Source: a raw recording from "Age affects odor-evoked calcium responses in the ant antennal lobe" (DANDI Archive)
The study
The authors image odour-evoked calcium signals in the antennal lobe of living clonal raider ants (Ooceraea biroi), about two weeks old (nurse-like) or two months old (forager-like), to ask whether odour coding differs with age. Stimuli are five general odorants, two alarm pheromones or paraffin oil solvent; odours are at 3% or 48%.

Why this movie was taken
It is one trial of that collection, not chosen for what it shows. A 61-day-old worker (clonal line B; ie1-DsRed, ObirOrco-QF2, 15xQUAS-GCaMP6s) is given 48% isopropanol, triggered from 2.4 to 7.4 s. The same ant has another isopropanol trial. GCaMP6s reports calcium in Orco-positive olfactory sensory axons in the glomeruli. Two-photon, right antennal lobe; up is lateral, right is anterior, though the picture may be rotated or mirrored. Top row: mean of 4 planes 25-70 µm deep; bottom row: 85-130 µm. Left: fluorescence, contrast set separately for each row. Right: dF/F against the first 3 volumes (dark grey no change, brighter a rise, black a fall). 40 volumes, 1.21 s apart, 0-47.18 s; 0.385 µm per pixel. Only 8 of 33 planes are used. Aligned in x and y only: depth shifts can cause flicker or mottling, and bleaching can cause slow dimming.

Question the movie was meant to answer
Does calcium in the glomeruli change around the isopropanol stimulus, and if so where, when and for how long?

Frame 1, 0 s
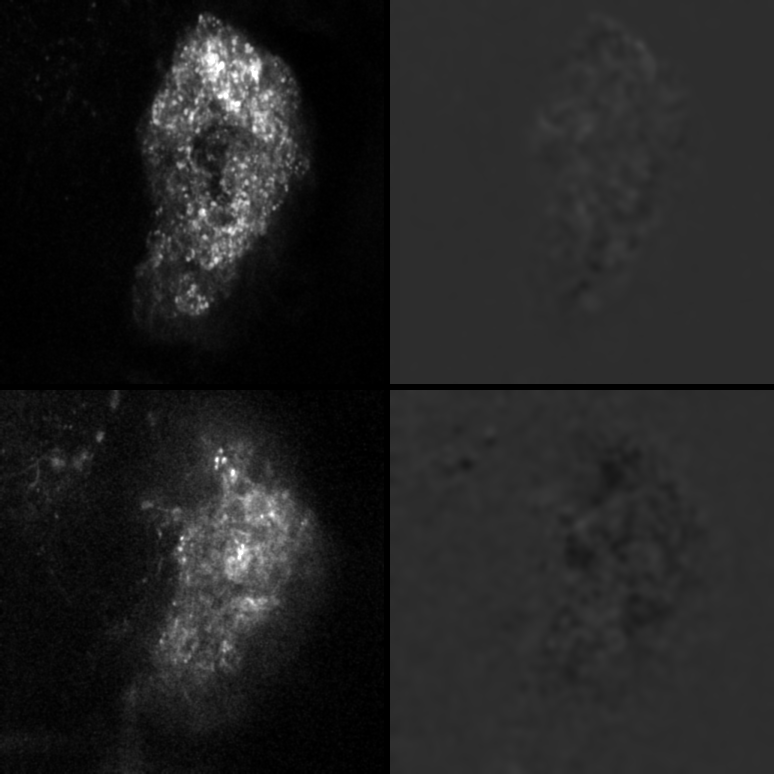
The antennal lobe, the ant's first olfactory centre, is at rest here, before isopropanol arrives. Olfactory sensory neurons in the antenna carry odorant receptors paired with Orco, which together form odour-gated cation channels. When an odorant opens them, spikes run down the axons into the lobe, calcium enters the terminals and transmitter is released onto projection neurons and local interneurons. Axons sharing a receptor are thought to converge on the same glomerulus, and clonal raider ants have about 500 glomeruli, so an odour can be encoded by which ones light up. GCaMP6s reports that presynaptic calcium, though its slow decay will outlast the spiking.

Resting fluorescence already outlines the lobe: the shallow planes are packed with punctate signal, probably axon branches and terminals, around a dim core that may be poor in Orco-positive terminals. The deeper planes show more diffuse neuropil with a few bright clusters. Brightness here reflects sensor amount as well as calcium, so it does not identify active glomeruli. No glomerulus stands out with a rise. The faint dark patches in the deeper lobe mean only that this volume sits slightly below the three-volume baseline it belongs to, from a small depth shift or spontaneous fluctuation. The test is whether isopropanol raises calcium in particular glomeruli or broadly, and how long any rise lasts.

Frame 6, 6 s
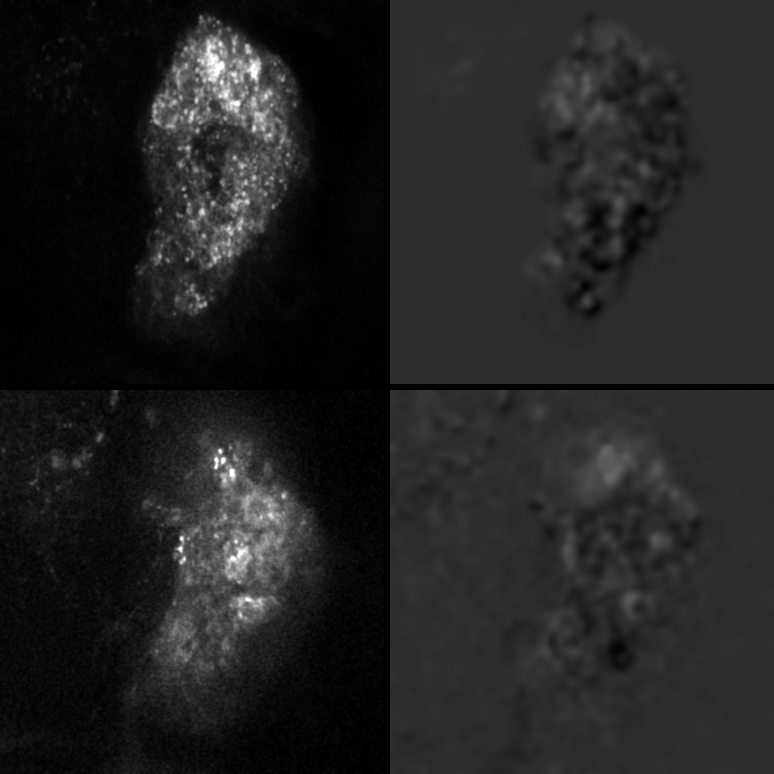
Isopropanol is being delivered, and the first sensory terminals seem to respond between about 5 and 6 s, roughly 3 s after the trigger, probably because the odour takes time to reach the antenna. In the shallow lobe a lateral-posterior patch roughly 25 µm across, probably several glomeruli, rises by about 13% while the rest of that depth stays near or below baseline. In the deep lobe a compact spot near the anterior edge starts to rise in the same volume. Odour-opened receptor-Orco channels driving spikes into particular axons could produce such local, simultaneous starts; if so, both should build and then fade.

The diffuse patch at the deep lobe's lateral end is less convincing. It steps up from below baseline at 2.4 s, leaving almost no time for odour to arrive, and bright puncta on the posterior margin step up with it. The same structures step up in the same volume when this ant is given alarm pheromone, so tissue moving in depth is the likelier cause. Interleaved shallow rises and falls, with losses strongest medially, likewise need not mean reduced firing.

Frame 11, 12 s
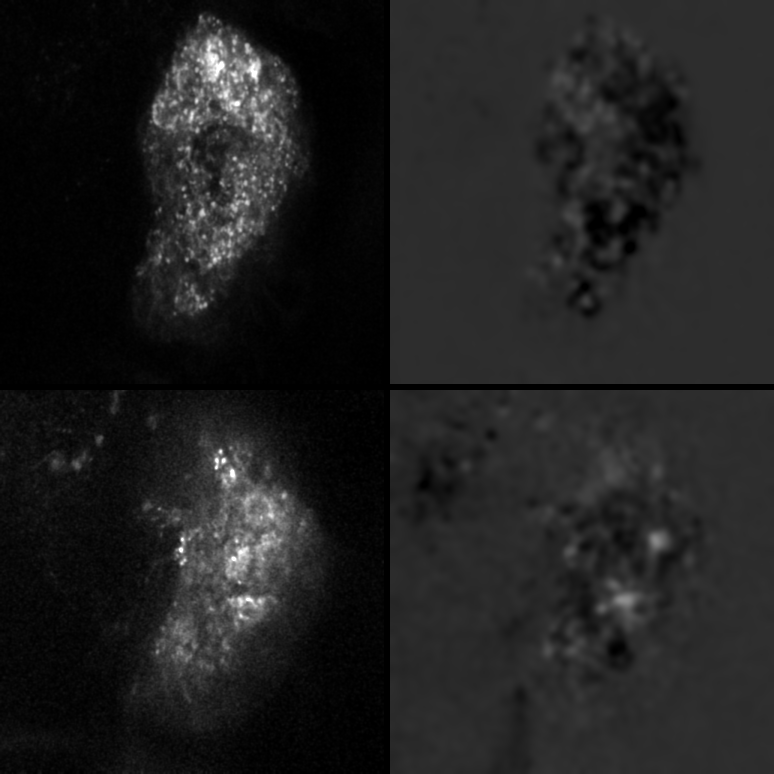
The terminals' response to isopropanol peaks in this interval, at both depths. The shallow lateral-posterior patch is strongest at about 7 s, as delivery ends, and has largely faded by 12 s. The deep anterior focus, about 6 µm across and so probably one glomerulus, climbs from about 20% at 6 s to nearly 60% at 8 s and is still above 40% at 12 s. Presynaptic calcium therefore outlasts the odour pulse, through lingering odour, continued firing or slow GCaMP6s decay. In this ant's other isopropanol trial the same two places rise with nearly the same timing, and with alarm pheromone neither does clearly, so movement alone is an unlikely explanation.

A third rise, farther medial in the deep lobe, climbs in step with the focus to about 50% by 10 s. It lies on a bright cluster whose texture changes, and its counterpart in the other isopropanol trial is weaker and briefer, so movement may contribute.

The diffuse lateral patch holds until about 10 s, then fades substantially by 12 s, structures outside the lobe dim, and shallow losses spread along the anterior margin. Depth drift and bleaching explain these better than inhibition.

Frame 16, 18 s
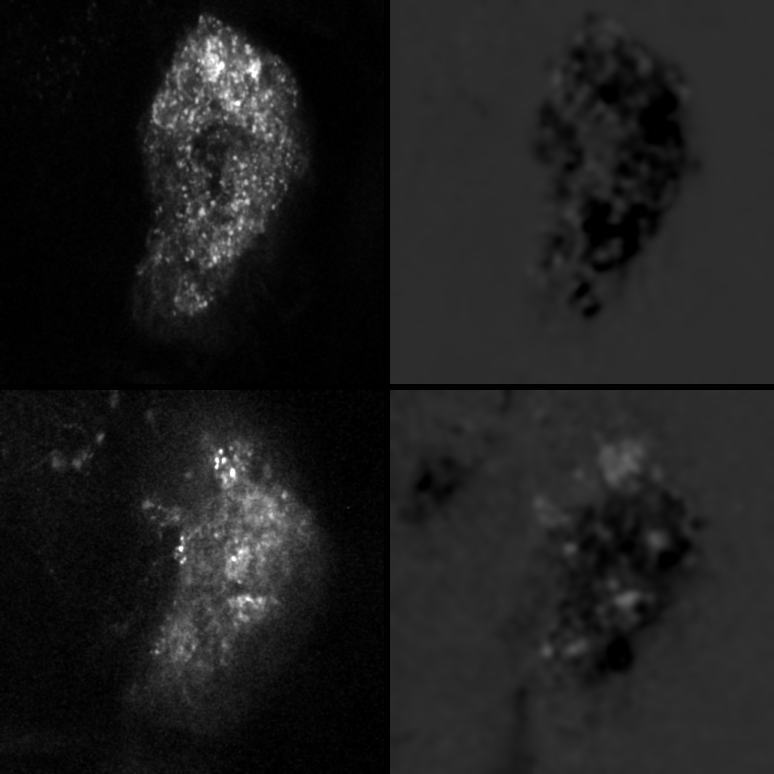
The isopropanol response is subsiding at both depths. The shallow lateral-posterior patch is back at baseline by about 15 s, while the deep anterior focus falls from nearly 40% at 13 s to about 13% at 18 s. The focus takes some 6-7 s to halve from its peak, which seems long for GCaMP6s decay alone, so lingering odour or continued firing probably contributes. The earlier end of the shallow signal may mean that those receptor types need more isopropanol and drop out first as it thins, though that is a guess. The surrounding neuropil dims too, so part of both declines is shared drift or bleaching.

The medial streak fades along a similar course, from about 46% at 13 s to 23% at 18 s, as an odour response would, but it remains on its changing bright cluster and stays ambiguous. The diffuse lateral patch behaves differently: it recovers by 13 s and stays up through 18 s. A delayed or spontaneous calcium rise is possible, but a reversible depth shift fits better, with a weaker posterior rise appearing as losses deepen across both depths.

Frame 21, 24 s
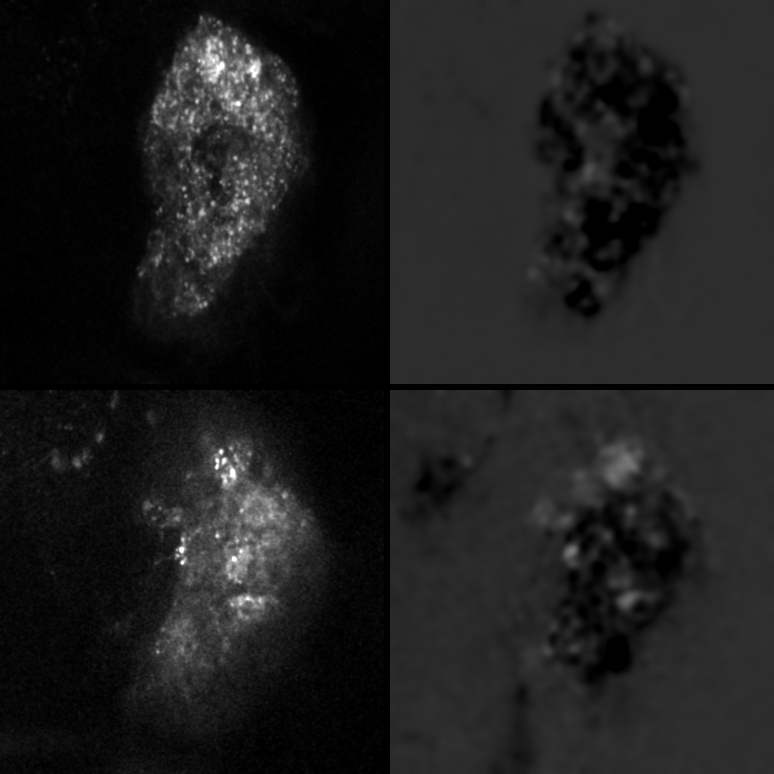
The deep anterior focus, the compact part of the isopropanol response, reaches baseline at about 21 s, some 13 s after delivery ended. It is faint at 18-19 s and then only slightly brighter than its surroundings, which have themselves sunk below baseline, so a small residue of calcium may remain in these terminals at 24 s and the exact endpoint is uncertain. The shallow lateral-posterior patch has already sunk below baseline with the rest of its depth.

No new terminals show an odour-like time course. The lateral patch dips at 21 s, then is stronger at 24 s, almost 17 s after delivery ended. In that same volume bright puncta on the posterior margin strengthen, the medial streak partly recovers, the small medial-posterior rises nearly disappear and the deep lobe becomes more mottled. Such simultaneous, opposite changes point to tissue shifting in depth, although spontaneous firing could contribute. Losses deepen in the shallow lobe, consistent with continuing drift or bleaching rather than inhibition of sensory terminals.

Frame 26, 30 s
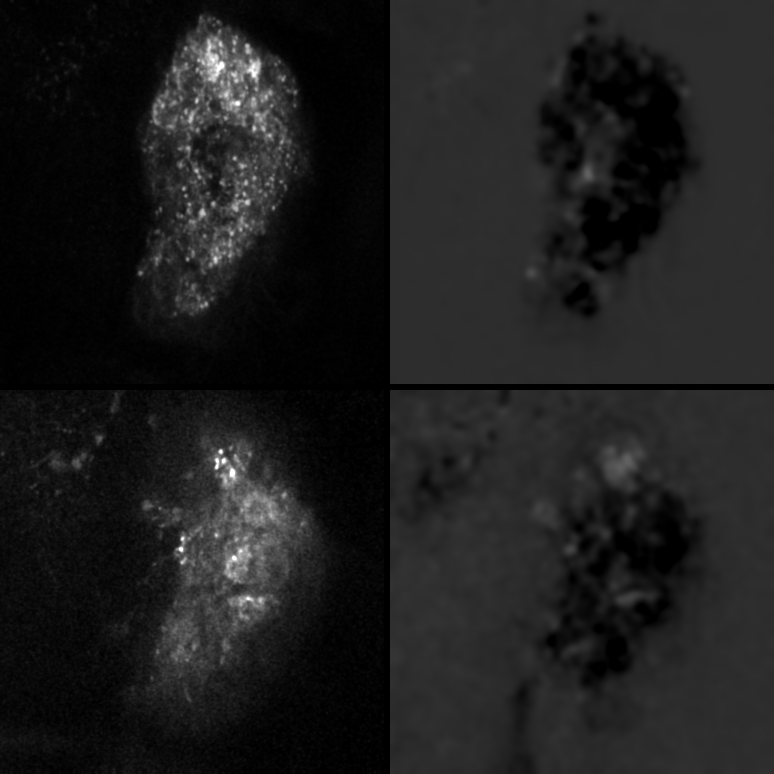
The antennal lobe shows no new odour-like calcium response more than 20 s after delivery. The last trace of the deep anterior focus merges into its surroundings by about 29 s and does not return, so the terminals that responded to isopropanol did so in a single episode with no late rebound.

The remaining rises fall together in one volume at about 28 s: the medial streak drops to near baseline, the posterior-margin puncta lose almost half their rise, and the lateral patch weakens but stays raised. Calcium clearance could contribute, but separate terminals falling at once fits a depth shift. At 29-30 s fine processes and puncta outside the lobe, posteriorly and laterally, come back into view at both depths after dimming since about 10 s. Neurites are very unlikely to grow this fast, so the tissue has probably moved back toward its starting depth. The shallow lateral-posterior patch does not brighten again when this happens, which supports reading its earlier rise as calcium and not as displacement. The deepening lobe-wide losses still cannot be read as sensory inhibition, with bleaching probably adding to them.

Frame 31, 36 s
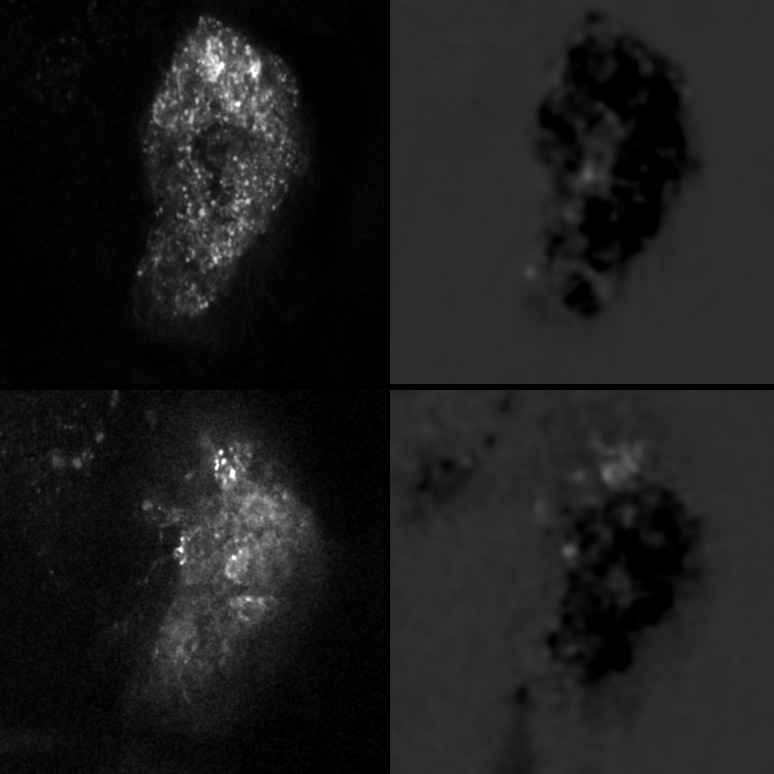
The sensory terminals show no new odour-like activation almost 30 s after isopropanol ended, and the deep anterior focus stays silent. The main change is in the medial streak: it is clear at 31 s, thins by 33 s and is essentially gone by 35 s. Calcium clearance could do this, but the bright cluster beneath it changes outline over the same volumes, as does the neighbouring ring-like cluster. That favours different parts of the same terminals passing through the imaged planes, so the streak is a weak candidate for an odour response.

The lateral patch persists without steady decay, although its outline becomes more ragged by 36 s. A rise lasting this long after delivery fits displaced tissue better than isopropanol-driven firing. A small rise on the bright puncta at the lobe's posterior margin strengthens unevenly, probably for the same reason. Deep losses become more continuous while the shallow pattern barely changes, so drift and bleaching remain likelier than inhibition.

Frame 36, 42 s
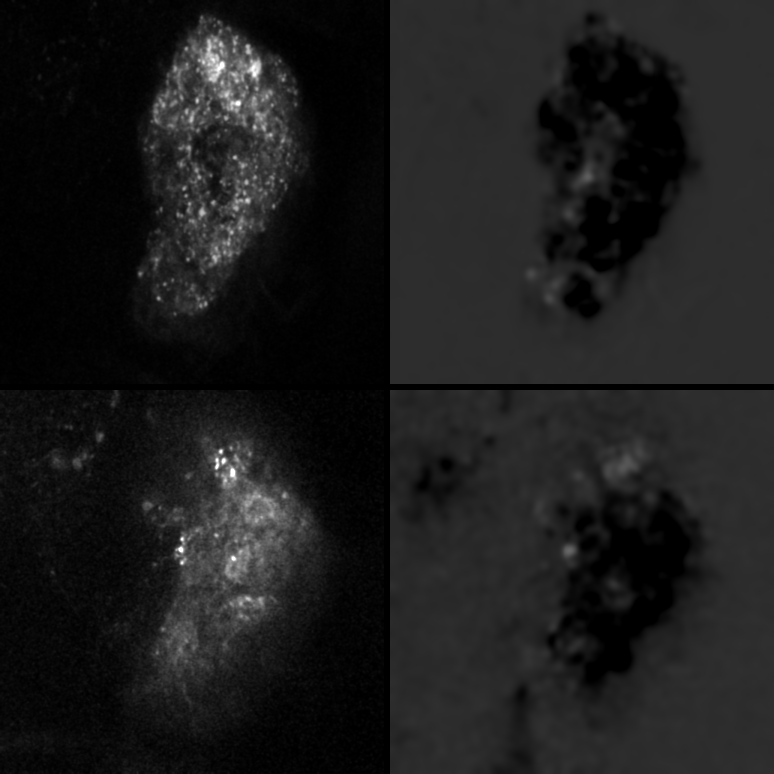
The sensory terminals still show no odour-like activation about 35 s after isopropanol ended, and the deep anterior focus remains silent. The long-lasting lateral patch weakens modestly between about 38 and 42 s without disappearing. Falling calcium or bleaching could contribute, but so gradual and incomplete a change, so late, does not fit a simple odour response. The posterior-margin puncta hold their small rise.

The shallow lobe does gain a weak, patchy rise at its medial-posterior end, beside a spot already raised at 36 s; it becomes clearer by 40 s and persists. Spontaneous firing in a few axons is possible, but its timing argues against isopropanol. The deep ring-like and medial clusters change texture over the same volumes, so continuing depth drift is the likelier common cause. Within the deep losses, faint patches shift between volumes without building into a response, and the broad losses remain, giving no new reason to infer inhibition.

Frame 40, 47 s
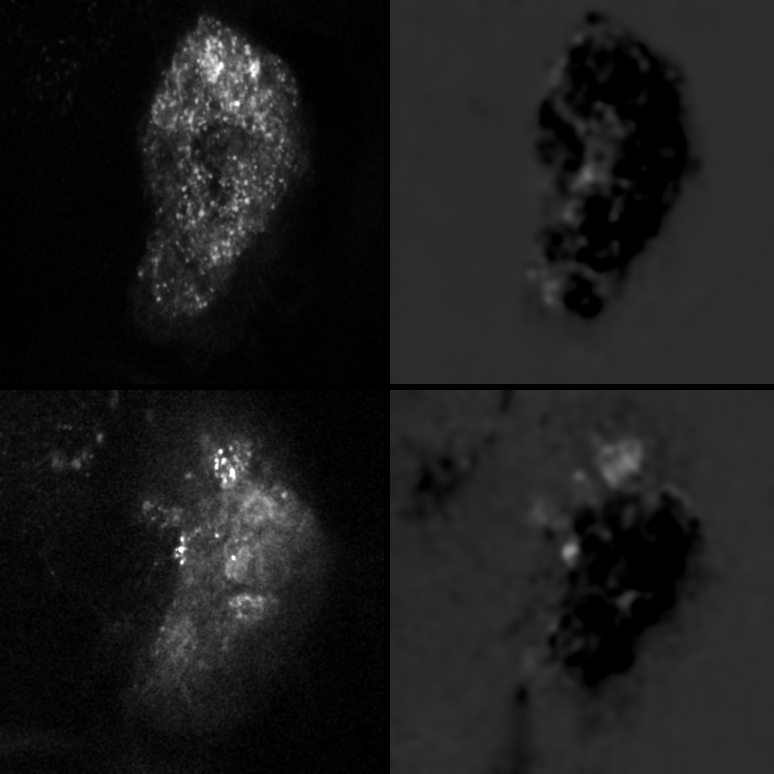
The sensory terminals end the recording without a new odour response, almost 40 s after isopropanol stopped, and neither the deep anterior focus nor the shallow lateral-posterior patch has returned. The late rises now go up and down together: the lateral patch, posterior-margin puncta and a small remnant of the medial streak strengthen by 45 s, weaken at 46 s and return at 47 s. Separate receptor types could fire together spontaneously, but the bright clusters also change texture in step, so the tissue is probably shifting back and forth in depth.

Overall, this trial holds two rises with an odour-like time course, both beginning at 5-6 s: the shallow patch, over by about 15 s, and the deep anterior focus, back at baseline by about 21 s. Both recur at the same places and times in this ant's other isopropanol trial and neither is clear in its alarm-pheromone trial, so they are probably real responses to isopropanol. The lateral patch does not recur. The persistent broad losses still fit drift and bleaching better than sensory inhibition.

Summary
Olfactory sensory neurons carry odour signals from the antenna into glomeruli, where spikes admit calcium and trigger transmitter release. GCaMP6s reports that presynaptic calcium. The lobe starts at rest, its shallow planes densely punctate and its deep planes more diffuse. Isopropanol is triggered from 2.4 to 7.4 s, and two groups of terminals begin to respond at 5-6 s. A shallow lateral-posterior patch roughly 25 µm across, probably several glomeruli, peaks at about 7 s and is over by about 15 s. A compact deep focus near the anterior edge, probably one glomerulus, peaks near 60% at 8 s, is faint by 18 s and reaches baseline by about 21 s. Both recur in this ant's other isopropanol trial. A deep medial streak rises and first fades in step with the focus, but lies on a bright cluster that changes texture and drops abruptly at 28 s, so it stays ambiguous. A diffuse deep lateral patch steps up at 2.4 s and persists, fluctuating, to 47 s, which fits a depth shift. Losses deepen across both depths over tens of seconds, fitting drift and bleaching better than inhibition.

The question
Yes, probably, in a few places. Calcium rises from 5-6 s in the shallow lateral-posterior lobe (about 13% on average, up to 25% locally; strongest at 7 s, over by 15 s) and in the deep anterior focus (20% at 6 s, nearly 60% at 8 s, above 40% at 12 s, 13% at 18 s, at baseline by 21 s). The focus outlasts delivery by about 13 s. The second isopropanol trial shows the same two rises with nearly the same timing, and the alarm-pheromone trial shows neither clearly. The deep medial streak is a weaker candidate (about 50% at 10 s), since its counterpart in the second trial is smaller and briefer. The lateral patch is not a convincing response: it starts with the trigger, does not recur, and a similar step occurs with alarm pheromone. Depth motion is uncorrected, no solvent trial was compared, and only 8 of 33 planes are sampled, so sizes are approximate and other responses could be missed.

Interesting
1. The two rises start together but end apart: the shallow patch returns to baseline about 6 s before the deep focus. Their receptors may differ in sensitivity, so that one drops out first as the odour thins, or one set of neurons may fire on. The order repeats in the second trial, and in another older ant deep foci also rise at 5-6 s and fade over more than 10 s, so odour may linger at the antenna. Moderate confidence in the timing, low in its cause. A concentration series, odour-concentration measurements and antennal recordings would test this.

2. The shallow lobe surrounds a dim core throughout. The core may hold axon tracts, projection-neuron or local-interneuron processes, or glia instead of Orco-positive terminals. The core itself is clear; its identity is a guess. Synapsin and Orco staining with DsRed and nuclear labels would show what fills it.

3. Signal loss is uneven: shallow losses are heaviest anteriorly and medially, while the posterior-central region is spared and even gains a little. Bleaching alone should be more uniform, so tilt during drift is likely; falling resting calcium in some terminals is possible. Moderate confidence in the pattern, low in its cause. Full-stack registration, odour-free recordings and a calcium-insensitive label in the same axons would separate these.

